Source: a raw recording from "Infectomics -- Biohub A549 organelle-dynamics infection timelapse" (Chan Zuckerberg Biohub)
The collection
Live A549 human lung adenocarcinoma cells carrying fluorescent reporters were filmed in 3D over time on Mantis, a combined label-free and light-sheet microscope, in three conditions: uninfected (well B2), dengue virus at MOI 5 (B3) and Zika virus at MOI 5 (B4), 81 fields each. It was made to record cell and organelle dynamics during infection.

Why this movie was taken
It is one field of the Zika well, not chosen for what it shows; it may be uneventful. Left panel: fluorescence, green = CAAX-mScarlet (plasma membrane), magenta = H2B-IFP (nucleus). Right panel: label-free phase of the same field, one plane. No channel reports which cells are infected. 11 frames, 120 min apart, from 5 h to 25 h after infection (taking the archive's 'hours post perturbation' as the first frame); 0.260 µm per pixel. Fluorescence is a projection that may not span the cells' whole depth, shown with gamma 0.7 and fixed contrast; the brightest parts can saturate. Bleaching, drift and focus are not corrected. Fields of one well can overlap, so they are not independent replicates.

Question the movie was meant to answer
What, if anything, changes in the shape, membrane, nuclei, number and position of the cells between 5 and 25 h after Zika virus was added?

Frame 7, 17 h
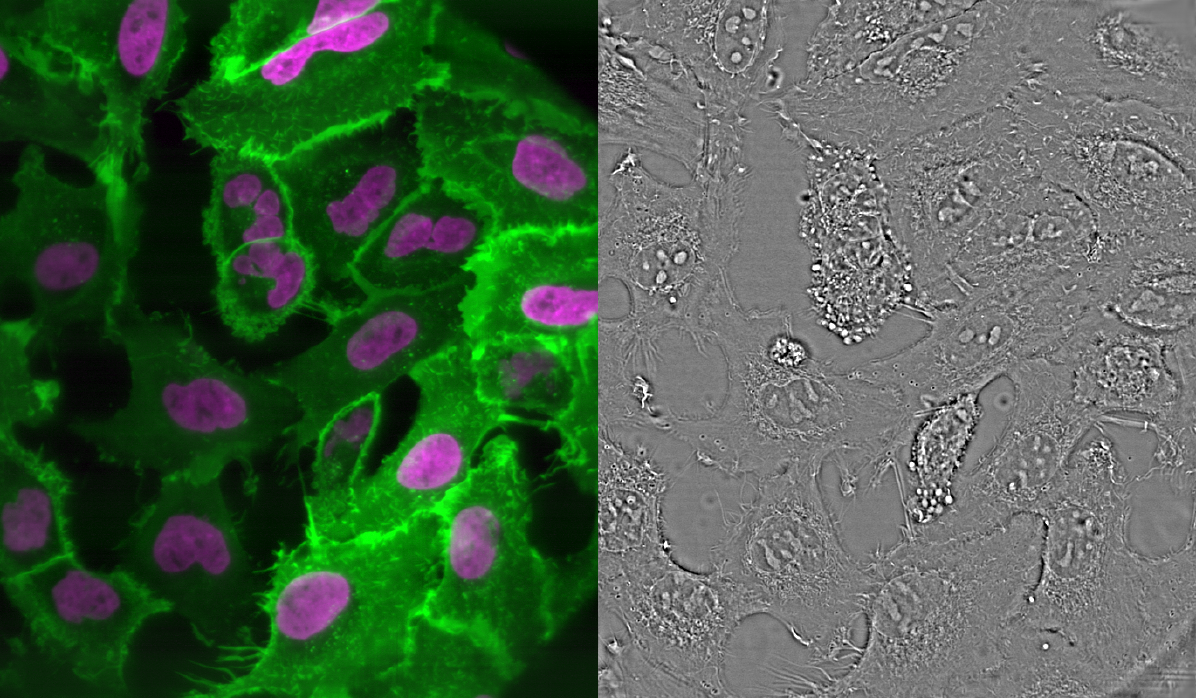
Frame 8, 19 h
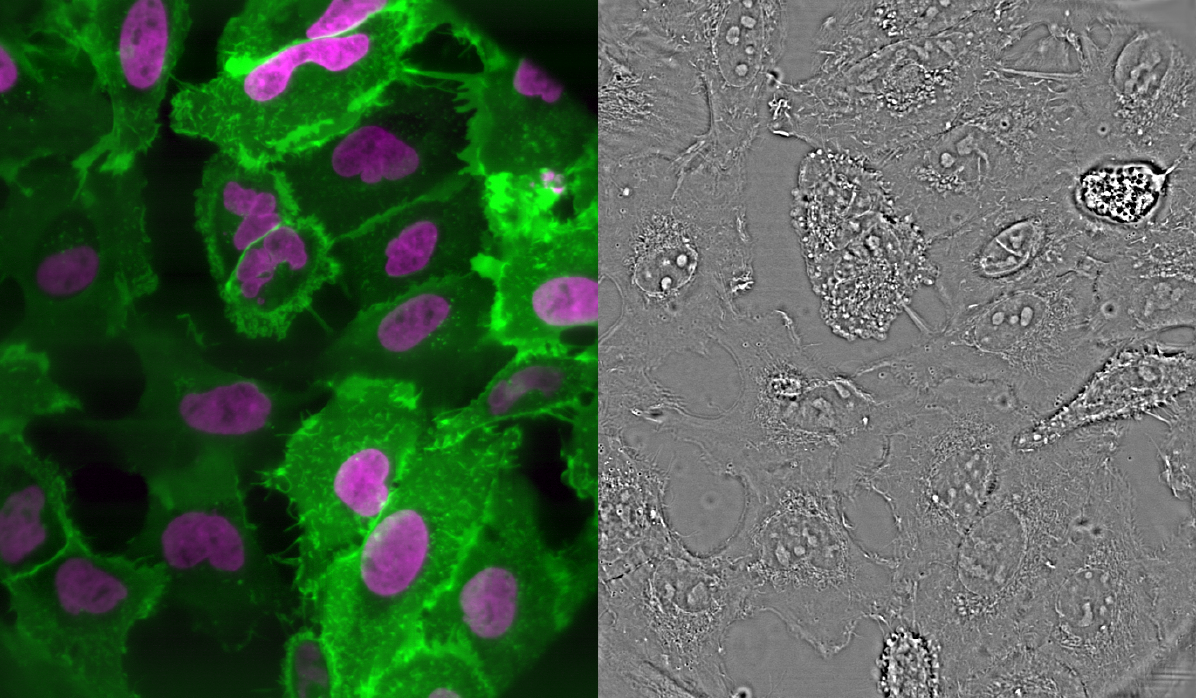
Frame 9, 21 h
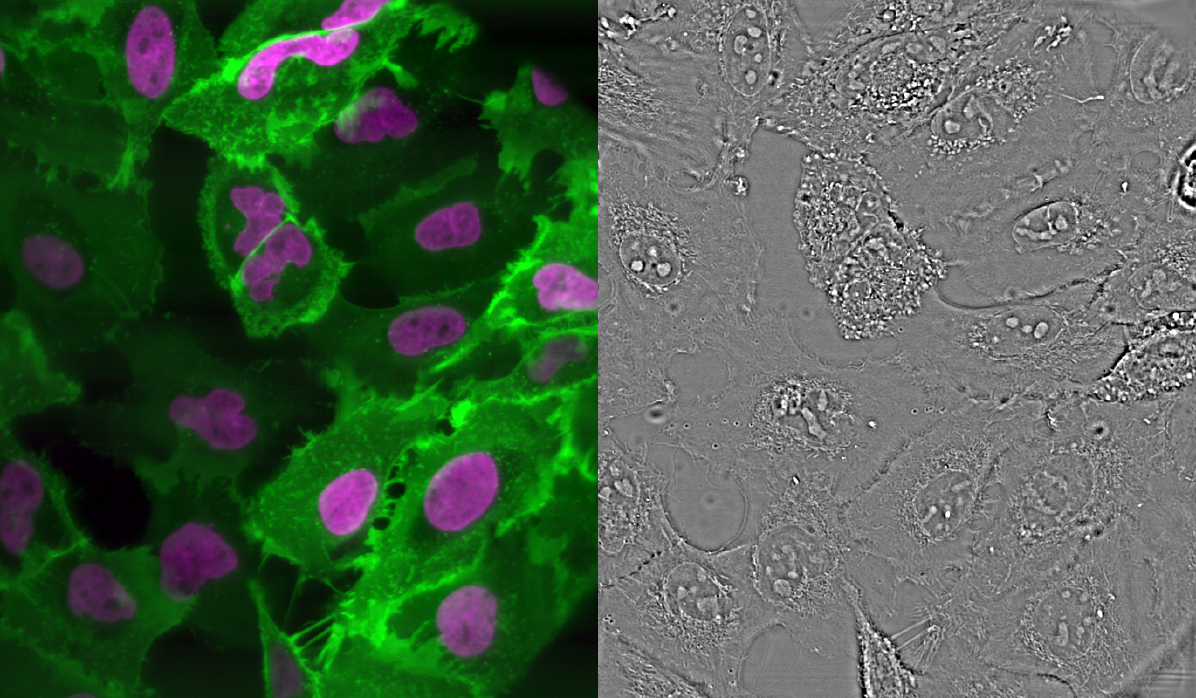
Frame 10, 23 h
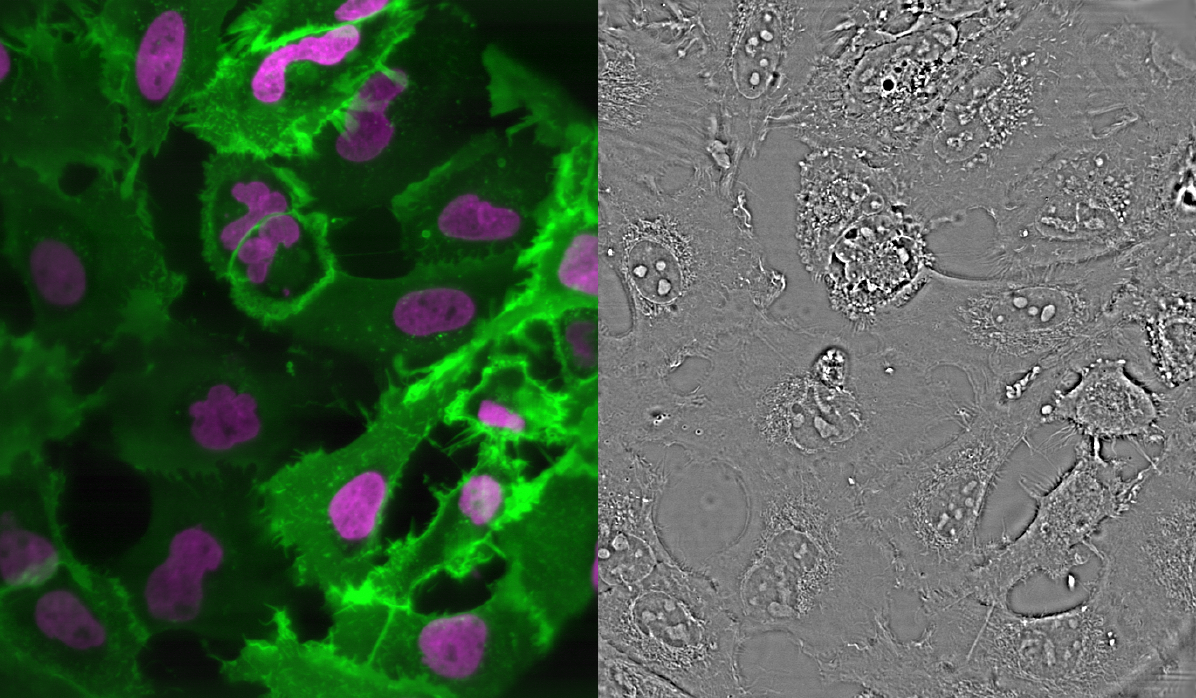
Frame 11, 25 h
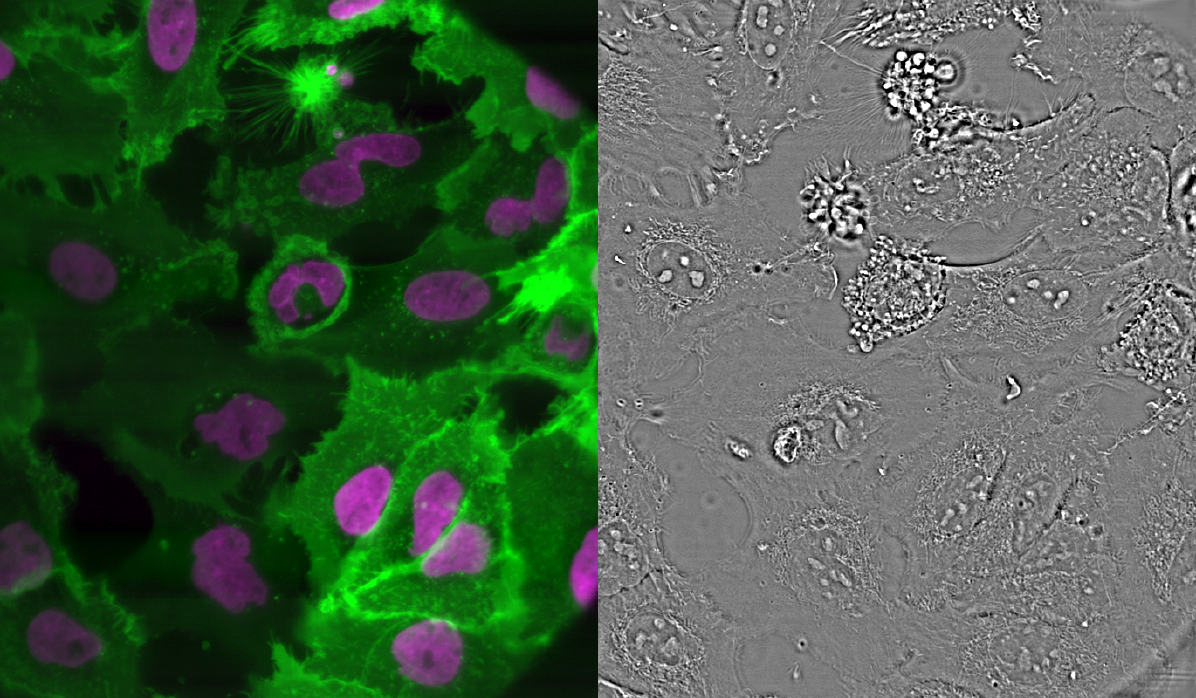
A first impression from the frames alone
Interphase nuclei of spread cells become rosette-shaped or dumbbell-shaped late, without division. Seen: the central nucleus lobes from 21 h with nucleoli still visible, and by 25 h two spread neighbours of the dying cells have drawn-out nuclei. No rounding or doubling precedes this in the central cell. The summary's comparison found lobed outlines rising in three Zika fields but not in three uninfected fields. Established: Zika can build a ring-shaped ER compartment beside the nucleus (PMC13517270). Inference: rosette and dumbbell shapes may have different causes, with many-sided indentation or a softened lamina giving rosettes, and stretching or a single compartment giving dumbbells. Repeated cells, one well per condition and no infection marker limit this.

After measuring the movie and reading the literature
Lobed nuclei in Zika field follow recent divisions
The oddly lobed nuclei seen late in this Zika-exposed field are real, but 4 of 4 named or sister nuclei (from only 2 divisions, one leaving a DNA thread between the sisters) came from cells that had divided roughly 8 to 16 hours earlier; whether the division or the virus caused the shape is untested.

Two tests come first because they are missing or unfavourable: daughters of equal age in uninfected wells were not tracked, and in another Zika field about three nuclei lobed with no division seen. What follows about division therefore covers only the named cells of this movie.

The shapes are there. The central nucleus falls from solidity 0.97 at 19 h to 0.92-0.94 at 21-25 h, and two nuclei near the bright upper pair from 0.96-0.98 at 21 h to 0.81-0.82 at 25 h, while neighbouring ovals stay at 0.98.

The lineage is where the first account fails. At 9 h there is one large nucleus left of centre; at 11 h two small, notched nuclei stand in its place with close to its total H2B between them, joined by a thin H2B thread inside a narrow membrane stalk. The thread is clear at 11 and 13 h, faint at 15 h and reduced to dots by 17 h. One becomes the central rosette, the other the irregular spread cell below. The dumbbells are likewise sisters, from a division between 13 and 15 h. So 4 of 4 nuclei come from 2 in-movie divisions; 2 of 2 followed undivided nuclei stayed smooth. Lobing came 8-12 h after division, so 'interphase' holds but 'no doubling precedes this' does not.

Cause is untested. Three of the four became clearly smoother before lobing again, the bridge sister did not (at most 0.94), and some other daughters stayed smooth. A later force, from spreading, neighbours, a dying cell or a viral compartment, is inference. Bridged nuclei are known to be deformed (PMC12528419, a check, the nearest paper), and Zika raises abnormal mitoses in neural progenitors (PMC5180086).

Between wells, lobed single nuclei called by eye at 21 and 25 h made up 22 of 85 views in three Zika fields (9/26, 6/31, 7/28) and 4 of 97 in three uninfected fields (2/31, 0/23, 2/43). The main field was already at 25% early. Field permutation p is 0.10, the smallest possible. One well per condition, repeated cells, partly blind calls and no infection marker prevent attribution. Solidity undercounts rosettes, and one uninfected field has a rosette throughout.

The projection may not span the cells' depth, so a folded or truncated nucleus could look notched; it is unlikely to draw the thread or three successive frames of lobing beside stable ovals. No source paper exists. This is a new case of known kinds.

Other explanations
1. Zika perinuclear compartment or vacuole indents undivided nuclei (about 35% as a contributor in other fields, 15% for the named cells). For: in field_B_4_003000 about three nuclei become three-lobed or crescent-shaped, some against a round CAAX-poor zone, no division visible (by eye, one already had a bud at 9 h). Against: no such zone seen at the named cells; no ER or viral marker.
2. Pulling by neighbours and the dying cell as the late trigger of the dumbbells (about 40%). For: both sisters deform together at 23-25 h as a neighbour dies. Against: one event, no force readout.
3. Baseline A549 nuclear dysmorphia as sole explanation for the named cells (about 30%). For: an uninfected field holds a rosette nucleus from 5 to 25 h; the main field had 25% lobed calls at 7 and 11 h. Against: late fractions are higher in 3 of 3 Zika fields than in any uninfected field.
4. Projection, overlap, focus or segmentation (about 5-10%). The fluorescence is a projection that may not span the depth: a tilted, folded or truncated nucleus could look notched, and a cell above could add an outline. It cannot easily make a nucleus lobe over three successive frames beside stable ovals, nor draw a thread between two sisters inside a membrane stalk. The 3D stack was not available. Touching pairs were excluded by eye.
5. Softened lamina: not testable here.

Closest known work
NEAREST OPENED: PMC12528419 (passages): nuclei joined by chromatin bridges are under tension and deformed, needing LINC, lamina and actomyosin. Same: bridge plus deformed daughters. Differs: no virus, oval shapes, deformation with the bridge intact. Left as new: lobing that returns after the bridge fades, in one sister pair.
PMC5180086 (opened, passages): H2B live imaging of Zika-infected human neural progenitors; more abnormal mitoses, with laggards, micronuclei, multipolar spindles. Same: method and virus. Differs: cell type, 24-72 h; passages read do not follow later interphase lobing. Its Fig. 6 caption suggests related mitotic images.
PMC13672370 (search abstract only): mitotic slippage gives soft, variably deformed nuclei; polyploid cells, no virus.
PMC2851613 (abstract only): HeLa H2B-GFP; micronuclei and buds from bridges or in interphase.
PMC13517270 (opened): toroidal ER compartment beside the nucleus in MR766-infected SNB-19/HEK293T; consistent toroid only with MR766; passages read do not measure nuclear lobing; no A549.
PMC8699624 (opened by keyword): Zika viroplasm; no match for nuclear shape, kidney, indent, deform, lobed or A549.
PMC10322708 (opened, passages): micronuclei and bridges; no virus.

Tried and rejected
Focus or display artefact: rejected, ovals in the same frames keep 0.98. Dumbbells as two overlapping nuclei: unlikely, each tracked singly for 10 h, though its integrated H2B rises from 233 to 316 and 213 to 237 between 21 and 25 h, which growth or partial projection could give. Automatic solidity alone: contaminated by touching pairs, and its contrast is weaker: at the 0.92 cut, late 28, 30, 26% in Zika versus 20, 17, 6% uninfected. Panels were therefore called by eye in shuffled order; I recognised some main-movie nuclei, so only partly blind. The solidity cut largely missed the uninfected rosette in field_B_2_001006, so lobing in controls is undercounted; the automatic track meant to follow it started on the wrong nucleus and is not used. Divisions in controls were not tracked. A title search for a classic paper on nuclear shape and mitotic instability did not return it.

